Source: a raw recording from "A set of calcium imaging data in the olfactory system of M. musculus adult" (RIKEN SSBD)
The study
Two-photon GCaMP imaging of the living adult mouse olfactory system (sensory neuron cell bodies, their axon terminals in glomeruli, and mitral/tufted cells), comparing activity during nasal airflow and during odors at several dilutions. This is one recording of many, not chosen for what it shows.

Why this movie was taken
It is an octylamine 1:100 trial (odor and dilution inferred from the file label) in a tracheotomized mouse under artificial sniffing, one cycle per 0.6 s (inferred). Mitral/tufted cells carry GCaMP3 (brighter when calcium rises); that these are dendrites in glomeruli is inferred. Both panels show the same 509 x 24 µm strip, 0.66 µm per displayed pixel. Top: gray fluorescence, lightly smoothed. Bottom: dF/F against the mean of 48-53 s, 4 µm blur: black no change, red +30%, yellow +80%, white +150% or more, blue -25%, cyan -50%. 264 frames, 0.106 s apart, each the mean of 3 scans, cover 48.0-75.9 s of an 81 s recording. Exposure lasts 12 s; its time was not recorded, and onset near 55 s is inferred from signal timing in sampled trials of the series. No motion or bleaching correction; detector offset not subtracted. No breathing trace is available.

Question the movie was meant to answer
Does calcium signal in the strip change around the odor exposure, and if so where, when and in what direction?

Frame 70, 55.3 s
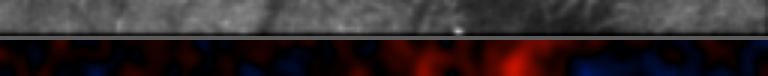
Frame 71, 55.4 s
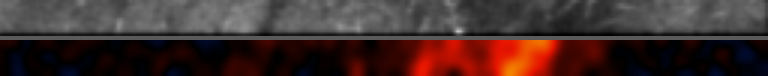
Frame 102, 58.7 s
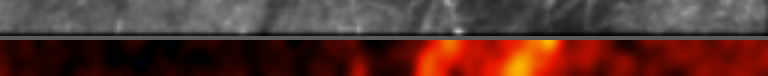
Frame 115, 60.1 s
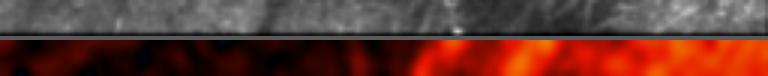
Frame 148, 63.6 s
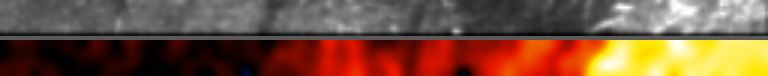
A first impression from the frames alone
Adjacent territories give opposite time courses to one odor: one jumps then sags, the other waits then builds. Seen: the early territory jumps at 55.3-55.4 s, peaks near 85% around 56-57.5 s and sags to about 35-45% by 63.6 s. The next territory is near baseline until about 56.4 s, then climbs to 100-130%, overtaking it. My notes record that in four trials the early jump stays near 55.3-55.5 s, while the late half-rise varies from about 59.5 to 61.4 s. Known: glomeruli can receive adapting or building sensory input during one odor. Inference: the trial-variable delay hints at a threshold or circuit step, though variable odor build-up in mucus could also produce it.

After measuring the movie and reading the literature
Neighboring odor zones: one instant, one seconds late
In four of four recordings of one odor in the same strip of a mouse's olfactory bulb, one patch responded at once and then partly faded, while the patch beside it took about four to six seconds longer and grew larger, with the wait longer in each higher-numbered file for reasons not tested.

The tests that would decide the mechanism could not be run: there is no blank trial, dose series, odor trace or sensory-terminal movie. What follows separates what is seen from what is inferred.

Seen. In 4 of 4 octylamine trials of one field, the dim stretch and the neuropil beside the bright spot brighten within a fraction of a second, then sag to a plateau, while the dense neuropil to the right rises slowly and grows larger in dF/F [8]. In the main movie the two early patches peak at 118% and 70% near 56.7 s and are at 71% and 36% by 63-64 s; the late territory reaches half-maximum at 60.6 s and 138% at 64.1 s [8, 30]. Percentages depend on region and on an unsubtracted detector offset [15].

Early half-rise varies by 0.17 s over the trials. Late half-rise moves through 59.24, 60.25, 60.56 and 61.25 s in file order, later in 3 of 3 steps beyond bootstrap noise; a weaker territory on the opposite side follows in 2 of 3 steps [30]. At a fixed 0.3 level the 18-19 step shrinks to one frame [25]. Four trials give a 1 in 24 chance of such an order by luck, and file number as trial order is assumed.

Could processing have made it? Averaging three scans (0.106 s) and 4 um blur cannot create delays of seconds. Drift is at most 0.26 um [6], and row matching or offset subtraction moves half-rise by at most 0.02 s [30]. Resting brightness rises from file to file [8], so comparisons of size are weak. The strip and time window are excerpts, so neighbors above and below are unseen.

Untested: cause. The late rise does not consistently deepen the early sag, though one trial pair points that way [11]. Similar early courses precede delays differing by 2 s [8, 30]. I favor differing sensitivity with a dose that builds over sniffs, about 60%; depletion or sensory adaptation would then delay insensitive territories on repeats. Small falls in response size [8, 30] fit this. Against it, the late territory prefers a time shift to a stretch [30], and it drops promptly at 67.4-67.5 s in 4 of 4 [15, 30]. A bulbar threshold, about 25%, remains; the third territory does not share the shift preference [30]. An airflow component in the early jump is also open.

The nearest paper opened shows the most sensitive glomerulus adapting while others facilitate, in the glutamate drive itself [19]; receptor block modestly alters slow patterns [27], and adaptation acts like dilution on a millisecond scale [28]. What is left is the file-ordered delay of seconds, in one field. The source paper could not be read [7, 29].

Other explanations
1. Bulbar threshold or circuit step, about 25%. For: late territory prefers shift to stretch, e.g. 16 to 20 rms 0.034 against 0.072; 16 to 19 0.039 against 0.064 [30]; the rise is mainly tonic, with the 1.67 Hz component near 0.02-0.03 before and after, against 0.06-0.10 in early B during odor [15]. Against: the preference is not universal (18 fitted from 19: stretch 0.044, shift 0.046 [11]) and absent in the third territory (16 to 19: stretch 0.020, shift 0.032 [30]); a graded threshold on rising input fits as well; blocking ionotropic glutamate receptors mainly reduced adaptation [27]. Needed test: terminal imaging; not available.

2. Late territory suppresses the early one, under 5% as main cause of the sag. Trial differences have no consistent sign: 16 minus 20 early B is +0.046 to +0.116 at 59.5-61.5 s with late +0.7; 16 minus 19 is -0.055 to -0.135 [11]. The second comparison supports some suppression, so a small effect is not excluded.

3. Early patch inhibits then releases the late one, about 5%. Early courses are similar while delays differ by 2 s [8, 30]. Slight early-size differences leave it open.

4. Motion, focus or display artefact, under 3%. Drift at most 0.26 um [6]; half-rise unchanged by row matching or offset [30]. Slow focus or laser change is real: resting brightness rises 0.275 to 0.333 in the left territory and file 16 sits 3.9 px (2.6 um) off [6, 8]. This affects sizes, not delays. Early B percent varies 1.18 to 2.08 with assumed offset [15].

5. Early jump is a valve or airflow response, 5-10%. The sustained 4-5% step in the left territory [8] is unexplained and fits this. No blank to test it.

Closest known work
PMC8059884 (opened, passages [19]) is nearest. Same: adapting and slowly facilitating glomeruli under one odor; one field where the most sensitive glomerulus adapts more at high dose while others facilitate; calcium follows glutamate (r 0.87-0.90 for the slow index). Differs: 2-4 s exposures, averaged trials, other odors. Left as new: only the multi-second late delay that lengthens by file order (3 of 3 steps, one field), not found in the passages read.

PMC8578712 (opened, passages [23, 27]): receptor block modestly changes slow dynamics; direct sensory input is the main drive. No multi-second delay in the passages.

PMC4585128 (opened, passages [18]): prior 30 s odor exposure reduces glomerular responses, attributed to reduced peripheral input. Amplitude, not delay.

PMC4672005 (opened, passages [28]): adaptation resembles lower concentration and delays mitral/tufted responses, by milliseconds.

PMC6768483 (opened, passages [24]): region- and odor-dependent rise times in receptor-neuron glomeruli; no repeat drift in the passages.

PMC6674558 (Spors 2006): tried, not available [26]; known only as a citation in [24].

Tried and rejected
- Drift, repeated frames, saturation as cause: too small [1, 6, 8].
- Row mismatch between files and detector offset as cause of the delay differences: half-rise changes by at most 0.02 s [30].
- Late rise as main cause of early sag: trial differences have no consistent sign [11].
- Early size unchanged over trials (first draft): withdrawn. Absolute rise grows (0.096 to 0.107 [15]) but so does resting brightness; dF/F and brightness-normalized rise fall [8, 30].
- Third territory as a full match in order: withdrawn; 2 of 3 steps [30].
- Amplitude-only difference between trials in the late territory: worse than a shift in every pairing fitted [11, 30].
- Pure shift as a general rule: withdrawn; third territory does not prefer it [30].
- Late territory lacking early input: it shows a 1.67 Hz component before odor in 4 of 4 (0.018-0.028, median 0.003) that the left control lacks [15]; neuropil or motion contribution not excluded.
- Part of a check's output was cut off; offsets and sniff analysis were rerun in checks.

